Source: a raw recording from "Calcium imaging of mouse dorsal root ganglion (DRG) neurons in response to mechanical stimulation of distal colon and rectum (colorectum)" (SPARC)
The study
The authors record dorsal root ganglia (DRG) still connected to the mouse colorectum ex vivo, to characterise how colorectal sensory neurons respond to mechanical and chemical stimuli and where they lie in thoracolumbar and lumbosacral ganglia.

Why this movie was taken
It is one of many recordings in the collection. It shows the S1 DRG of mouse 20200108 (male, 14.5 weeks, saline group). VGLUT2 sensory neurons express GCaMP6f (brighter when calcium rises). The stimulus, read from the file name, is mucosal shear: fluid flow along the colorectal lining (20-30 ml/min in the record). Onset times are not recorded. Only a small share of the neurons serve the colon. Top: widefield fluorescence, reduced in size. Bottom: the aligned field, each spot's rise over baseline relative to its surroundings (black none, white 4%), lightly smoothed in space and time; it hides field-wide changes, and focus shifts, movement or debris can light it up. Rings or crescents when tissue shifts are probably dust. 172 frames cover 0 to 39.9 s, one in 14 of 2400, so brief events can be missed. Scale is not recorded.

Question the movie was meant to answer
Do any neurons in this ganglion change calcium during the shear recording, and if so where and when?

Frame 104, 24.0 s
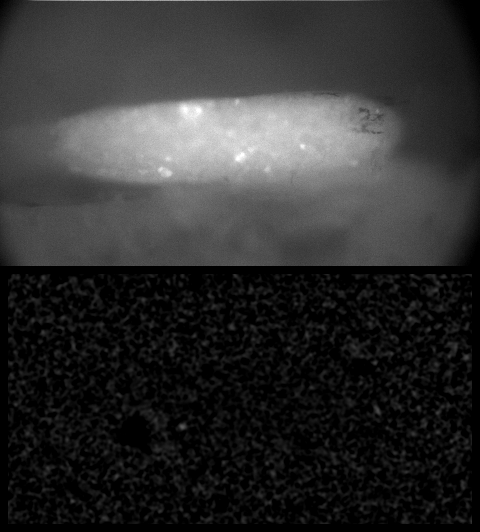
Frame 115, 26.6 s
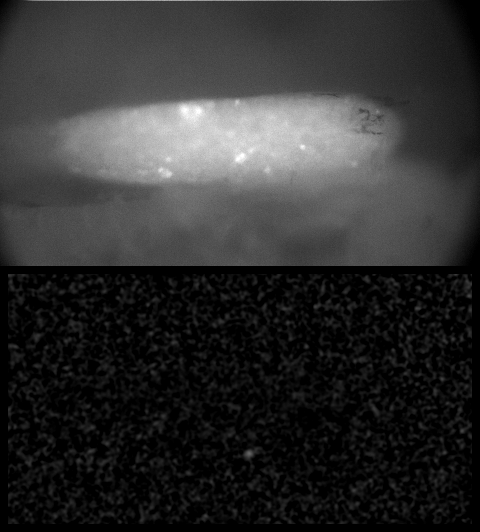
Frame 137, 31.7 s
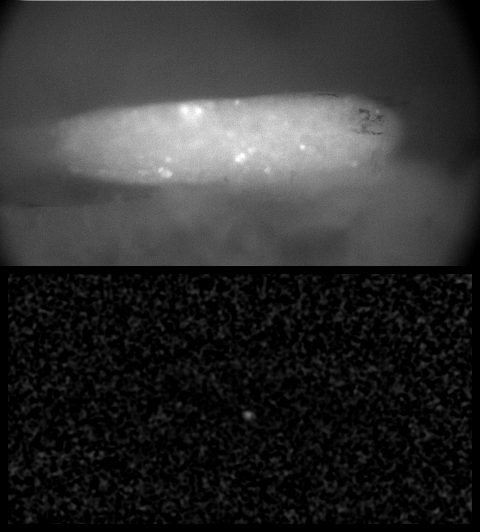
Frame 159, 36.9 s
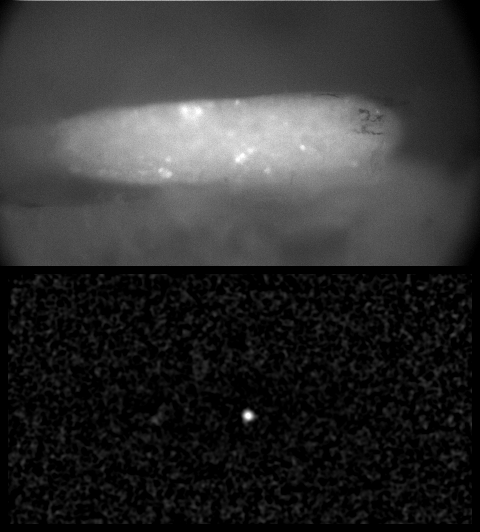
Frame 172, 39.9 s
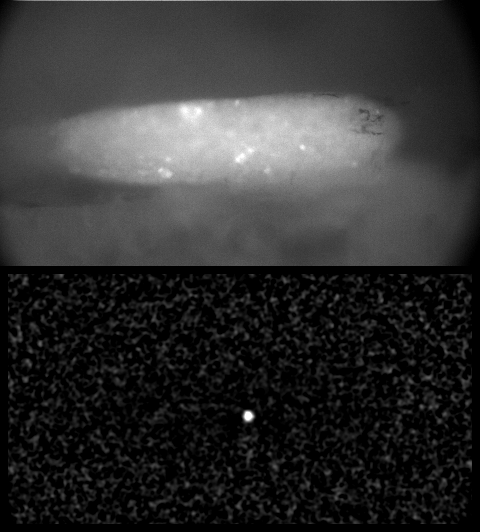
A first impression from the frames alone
A neuron silent for over 31 s begins a discharge that does not adapt before recording ends. Frames: no signal until about 31.5 s, the map's ceiling by 32.9 s, held near it to 39.9 s at about 8% above baseline with one sag. Established: one GCaMP6f transient fades in 1-2 s, so a plateau this long needs renewed calcium entry. Inference: a slowly adapting mechanosensitive ending under maintained flow, or a tonic or bistable neuron. A late start with no visible tissue movement at onset is unusual for spontaneous flicker. It is the best shear candidate, but flow timing is missing.

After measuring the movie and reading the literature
Bowel nerve cell brightens after flow apparently stops
A nerve cell that brightens late in one bowel-flow recording really does so, but about five seconds after the flow seems to end; because the same cell also lights up in all five other recordings of this ganglion that were opened, often when the bowel is stretched and sometimes with no apparent stimulus, it is probably a stretch-sensitive cell with ongoing activity and not a flow detector.

Not testable here: flow timing is unlogged, and there is no stimulus-free recording, nerve block or full-rate trace. The cause of the late rise is therefore untested.

What is seen is solid. In the main movie one compact cell beside the brightest pair is flat for about 31 s, begins to rise at 31.5-31.7 s, reaches about 8% and is still up when recording stops, after one sag to about 5%. It is measured in the raw panel, and five other bright spots change by less than 1%. Frame skipping or map smoothing could not create it, although widefield light from an overlapping cell cannot be excluded. Since a single-spike transient lasts about 1.3 s, repeated calcium entry, most simply sustained firing, is the likely source; that is inference.

The proposed meaning is weaker. The cell is active in five of five other movies of this ganglion. At distension steps marked by tissue movement, 7 of 11 gave a rise above 1.5%, and none of 3000 shuffles matched the mean; four inactive spots gave none. It is thus probably a colorectal stretch-sensitive neuron. Counting against this, three of the four steps in one movie gave no rise, and one counted rise began slightly before its movement mark. The same test is positive for other cells.

The main movie and one other shear movie share movement marks near 4 s and at 26.1 s, so flow probably ran between them. In the main movie the cell stays at baseline throughout and rises more than 5 s later. In the other two shear movies it was active for 36% and 68% of that window, so a flow response in some trials is not excluded. It is also high before the first step in one distension movie and rises 11 s after the last step in another.

A spontaneous contraction could explain the late rise: the ganglion jerks by about 0.2 px at 32.0-32.2 s, though after the rise begins. Intrinsic firing fits equally. A delayed response to flow ending deserves more weight than I first gave it: this cell has a late rise in two of three shear movies, and another cell in the third, but delays differ.

The nearest opened work is stretch-maintained discharge in mouse rectal endings and spontaneous human rectal firing with quiet gaps of up to 30 s. Against that background this is a new case of ordinary behaviour, in one cell of one ganglion of one mouse. Its use is cautionary: the same cell would be called flow-responsive in two trials and not in a third.

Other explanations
1. Intrinsic ongoing firing (within the best explanation): about 40%. For: onsets at unrelated times. Against: no stimulus-free recording exists here.
2. Spontaneous contraction or pressure change (within the best explanation): about 28%. For: ganglion jerk at 32.0 s; muscular afferents respond to contraction (review). Against: the jerk peaks after onset; none of the five other traced cells joins.
3. Delayed response to the end of flow: about 15%, raised on re-check. For: 2 of 3 shear movies show a late rise in cell A (main 31.5 s; lyr1_3 34.8 s, some 4-6 s after the tissue settled), and cell E has one at 30.6 s in lyr2_2. Against: absent for cell A in lyr2_2; delays differ; a similar late rise follows distension in lyr3_2.
4. Slowly adapting ending under maintained flow at 31.5 s (the first reader's idea): about 8%. For: active in the window in 2 of 3 shear movies. Against: at baseline in the window in the main movie, onset after its apparent end.
5. Injury discharge or calcium release unrelated to gut input: about 7%. Against: the step-linked rises.
6. Motion, focus, dust or display: about 2%. Against: compact raw signal, flat controls.

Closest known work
Nearest opened: PMC3791392 (passages): maintained stretch gives a maintained calcium discharge in mouse rectal afferent endings. Differs: endings not somata, muscle paralysed, no activity in unstretched colon.
PMC5298880 (passages): 24 of 28 human rectal nerves fire spontaneously, with quiet periods up to 30 s. Differs: human, mostly multiunit, electrical.
PMC7991386 (parts): same preparation and stimuli; evoked responses only in the parts read.
PMC6513768 (parts): same method; 8.3% of colorectal cells in S1, no muscular-mucosal cells there; 27 s recordings, too short for a 31 s onset.
PMC6288476 (passages): review; muscular afferents respond to contraction.
PMC11017743 (passages): spontaneous DRG calcium activity shown by lidocaine block; in vivo, inflamed limb, GCaMP6s.
Left as new: only a particular mouse S1 soma showing a multi-second rise some 5 s after apparent flow end, alongside distension responses.

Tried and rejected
Drift, focus and bleaching: registration plus local ring ratio, flat controls. Motion: regions excluding the cell show a small jerk just after onset. Step movement as the source of distension rises: four inactive bright spots, 0 of 11 steps each. The step test is also positive for cells D, E and F, and marginally for cell B (p 0.026, 1 of 11 steps), so it is not specific to cell A.

Corrected from the first draft: the statement that the third and fourth steps of lyr2_1 and lyr3_2 gave 4-10% except one was wrong. They gave 2.0 and 8.1% (lyr2_1) and -0.3 and 8.0% (lyr3_2). The first draft also said the late rise did not repeat; it does in lyr1_3.

Could processing have made it? The display panel is smoothed, baseline-subtracted and clipped, but the rise was measured in the unprocessed panel. One frame in 14 can hide single spikes and blur onset by about 0.23 s, and cannot create an 8 s local rise. Widefield projection may mix in light from an overlapping cell. Literature searches are keyword searches of open papers, so absence is weak evidence.

